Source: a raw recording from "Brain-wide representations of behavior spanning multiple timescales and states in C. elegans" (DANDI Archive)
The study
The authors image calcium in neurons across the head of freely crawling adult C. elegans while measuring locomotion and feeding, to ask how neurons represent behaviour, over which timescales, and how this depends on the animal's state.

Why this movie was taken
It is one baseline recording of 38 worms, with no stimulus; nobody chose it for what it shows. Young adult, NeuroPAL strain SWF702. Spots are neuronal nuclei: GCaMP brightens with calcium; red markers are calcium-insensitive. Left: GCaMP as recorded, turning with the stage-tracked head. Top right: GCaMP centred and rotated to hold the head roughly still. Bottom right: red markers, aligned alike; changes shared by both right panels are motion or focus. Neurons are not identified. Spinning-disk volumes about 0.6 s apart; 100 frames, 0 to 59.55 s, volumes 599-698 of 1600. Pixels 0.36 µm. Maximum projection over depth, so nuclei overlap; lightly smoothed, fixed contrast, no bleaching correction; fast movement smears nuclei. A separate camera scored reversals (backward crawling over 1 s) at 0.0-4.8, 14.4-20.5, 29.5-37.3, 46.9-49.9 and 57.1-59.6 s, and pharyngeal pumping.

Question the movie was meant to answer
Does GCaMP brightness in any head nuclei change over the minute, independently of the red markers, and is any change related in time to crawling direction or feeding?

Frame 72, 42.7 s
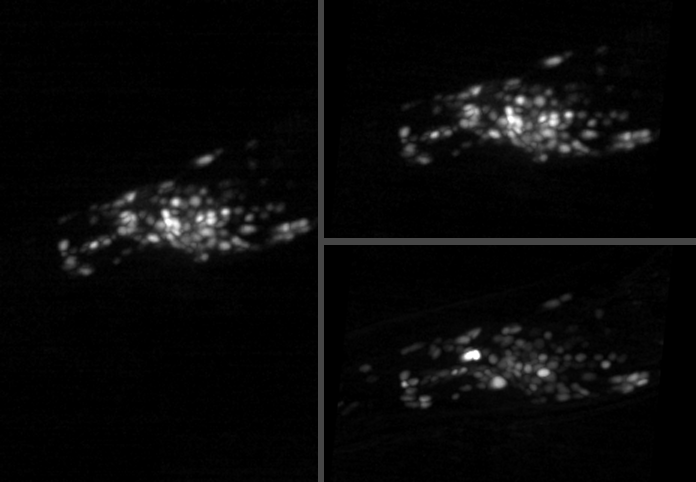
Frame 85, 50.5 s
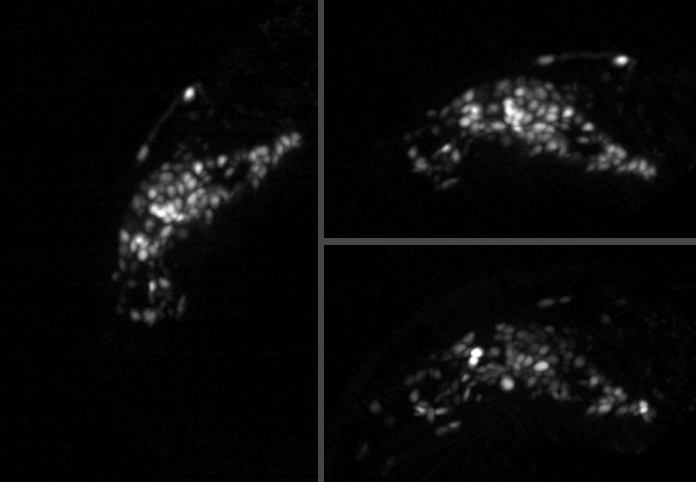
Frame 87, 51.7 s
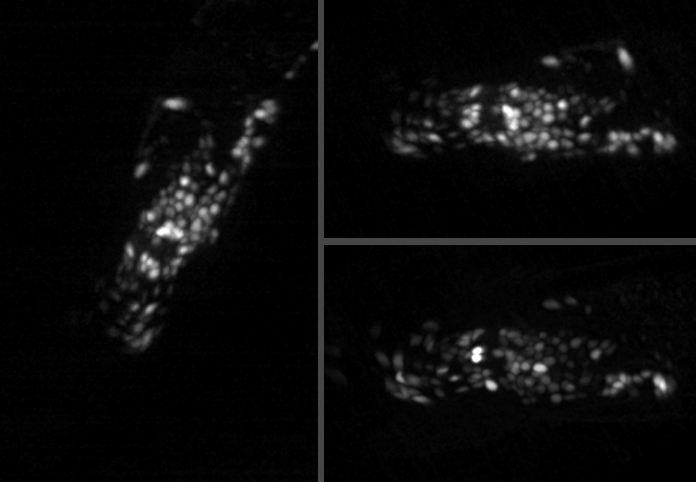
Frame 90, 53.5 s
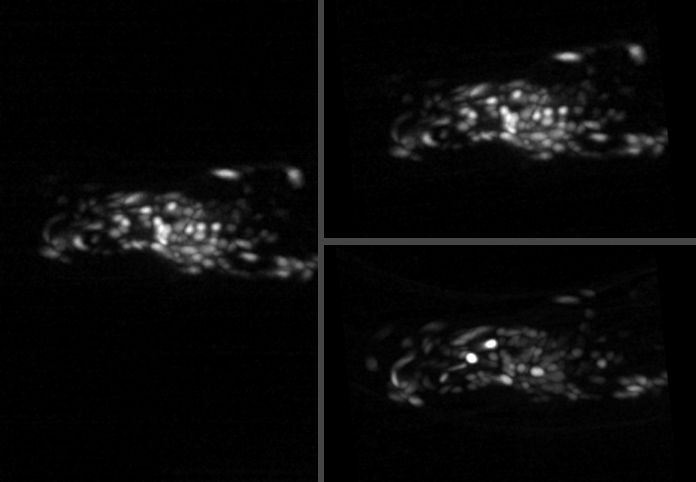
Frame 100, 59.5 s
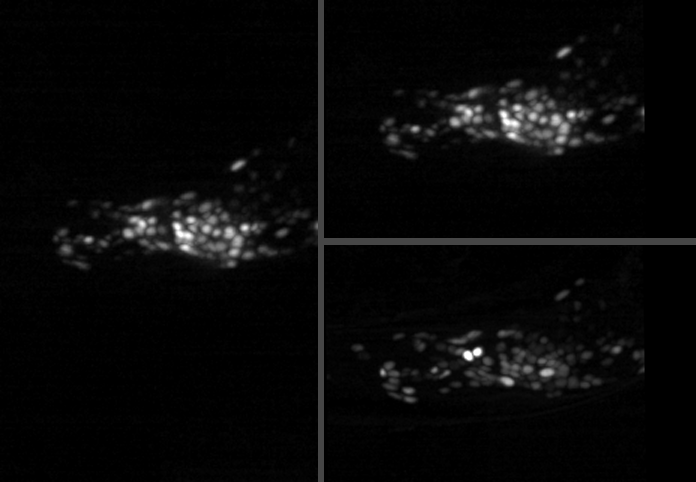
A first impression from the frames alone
Sudden, lasting lighting-up of a dorsal red-poor body with a process: possibly the head mesodermal cell in a defecation cycle rather than a neuron. Seen: at 48.1 s the place is in view and dark. By 48.7 s one of the brightest spots in the head is there with almost no red partner, and it stays bright for over 5 s, through the reversal end and into forward crawling, until it reaches the edge of view. It happens once in the minute. Established: GCaMP here is mainly nuclear and pan-neuronal, so a red-poor body with a visible process is unusual. The head mesodermal cell (hmc) lies dorsal to the rear pharyngeal bulb, has long processes, and is known from other work to take part in the roughly 45-60 s defecation motor programme. Inference: one abrupt onset in 60 s, no tie to direction and a dorsal site would suit a leaky-promoter hmc calcium event. A calcium event in a neurite, autofluorescent material, or a structure rolling into the imaged depth are all still open. The diffuse spot about 34 µm back at 46.9 s could be an earlier stage of the same signal or unrelated.

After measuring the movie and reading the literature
A probable gut-rhythm cell flashes in brain recordings
In 4 of 6 worms a faint cell on the back side of the neck suddenly glowed about tenfold or more with calcium; it looks like the head mesodermal cell, known to fire once per defecation cycle, but two of the four had just had a heat pulse and no cell marker or defecation record was available.

What could not be tested comes first. There was no hmc marker, no unprojected volume, no defecation record and no second event in any clip. Two of the four events came within about 8 s of a heat pulse.

The flash itself is real. In the main movie a faint green spot sits on the dorsal side, behind the isolated dorsal nucleus, in many earlier frames. It measures 19-70 units in baseline frames and 824 at 48.7 s, one volume after 19 at 48.1 s. It touches the display ceiling, stays near 800 to 51.1 s and then falls. The first reader was right about the jump and the lack of a strong red partner, but wrong that the place was simply dark. Red does rise with it, to 6-10% of green; bleed-through is the likely reason and was not tested separately.

A process lights up forward along the dorsal side, and another seems to run down from the body. A blurred spot further back is bright 2.4 s earlier. The neck may shorten 0.6 s after onset, though bending affects that measure.

Similar events occur in 4 of 6 worms: 2 of 4 spontaneous and 2 of 2 heated. Three were measured, with rises of about 8- to 20-fold, all clipped; one was judged by eye. The gut-like spot came first in two by measurement and one by eye; in the fourth it was not seen, with the view cropped. The two worms without an event were often cropped or unrecognisable at the site.

The head mesodermal cell fits best. Its body lies just above the rear pharyngeal bulb, with dorsal and lateral processes (PMC12377808). It spikes about 3 s after an intestinal wave that recurs about every 50 s (PMC10349088). I put cell identity at about 85% and a defecation cycle as the cause at about 70%. Against this, the signal halves in about 4 s rather than 9.55 s, and heat may have triggered two events. Three of four onsets fall within reversals, so independence from direction is not shown.

Maximum projection could hide movement in depth, and fixed contrast clips the peaks. Neither easily yields a jump in a spot already visible, with its processes, in several worms. A 60 s excerpt cannot show a rhythm.

The biology is already published. What remains is its likely appearance in these whole-brain recordings; the Cell paper could not be read. A decisive test would be recurrence across all 1600 volumes in unheated worms, against body contractions in the behaviour video.

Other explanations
- Heat-evoked event (a rival for cause, not for cell identity): possible for 2 of 4 events, which fall within about 8 s of the pulse. It cannot explain the main movie or rec_16049369, which had none.
- A neuron with a visible neurite (about 9%): for, a pan-neuronal strain; against, very little red marker and a process pattern that fits hmc.
- Another non-neuronal cell active in the same cycle (about 4%): not excluded without a marker.
- Entry from depth, focus or motion (about 2%): for, only a maximum projection was available, its first 2 planes are left out, red rises at onset, and the main spot is weakest just before. Against, a faint spot is already there in 3 of 3 measured worms and processes light up with the body.
- Autofluorescent gut or debris (under 1%): against, a large rise and fall within seconds.
- Link to reversal: 3 of 4 onsets fall inside a scored reversal (main 46.9-49.9 s; rec_16049380 17.4-26.5 s; rec_16049379 10.2-24.1 s); rec_16049369 does not. This speaks against the first reader's 'no tie to direction', but four events cannot settle it.

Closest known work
Nearest opened: PMC10349088 (passages), hmc study, Nat Commun 2023. Same: in freely moving adults, an intestinal calcium wave, then about 3 s later a large spike in the hmc body and processes, with neck contraction and mCherry flat. Differs: GCaMP was expressed on purpose in intestine, AVL and hmc; here it is apparent stray signal in a nuclear pan-neuronal strain, red is not flat, decay is faster, and AVL is not identified. Left as new: only the appearance of such an event in these whole-brain recordings.
- PMC12377808 (opened, passages), Development 2025: hmc position and process shape, which match; no calcium imaging of its own in the passages read.
- PMC9120479 (not opened; abstract): AVL and DVB fire after the intestinal pacemaker.
- PMC4657007 (not opened; abstract): locomotion patterns coupled to the defecation cycle.
- PMC7282515 (not opened; abstract): neuron-specific promoters can be active in non-neuronal cells; no calcium.

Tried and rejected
- Automatic tracking from the dorsal nucleus: lost the cell in several frames (83, 84, 91 and others) and sometimes took the neighbouring nucleus, so values were re-measured at hand-set positions.
- First neck measure, using the two brightest red spots: too noisy, replaced by a single red nucleus. It was done in the main movie only.
- Hand-set measurements that missed the body: rec_16049380 frames 39 and 43, rec_16049379 frame 33; not used.
- Bright round spot in rec_16049369, frames 1-58: first looked like an earlier event, but a separate faint body lies beside it, so it was taken as a different cell (by eye).
- Pumping pause: only 6 s means exist; the one spanning the event (48-54 s) is 1.9 pumps/s, the joint highest of the minute, so no dip is visible, but it is too coarse to test.
- First version of this report: overstated the rise as twenty-fold in all worms, the red as a constant 8%, and omitted the heat pulses.

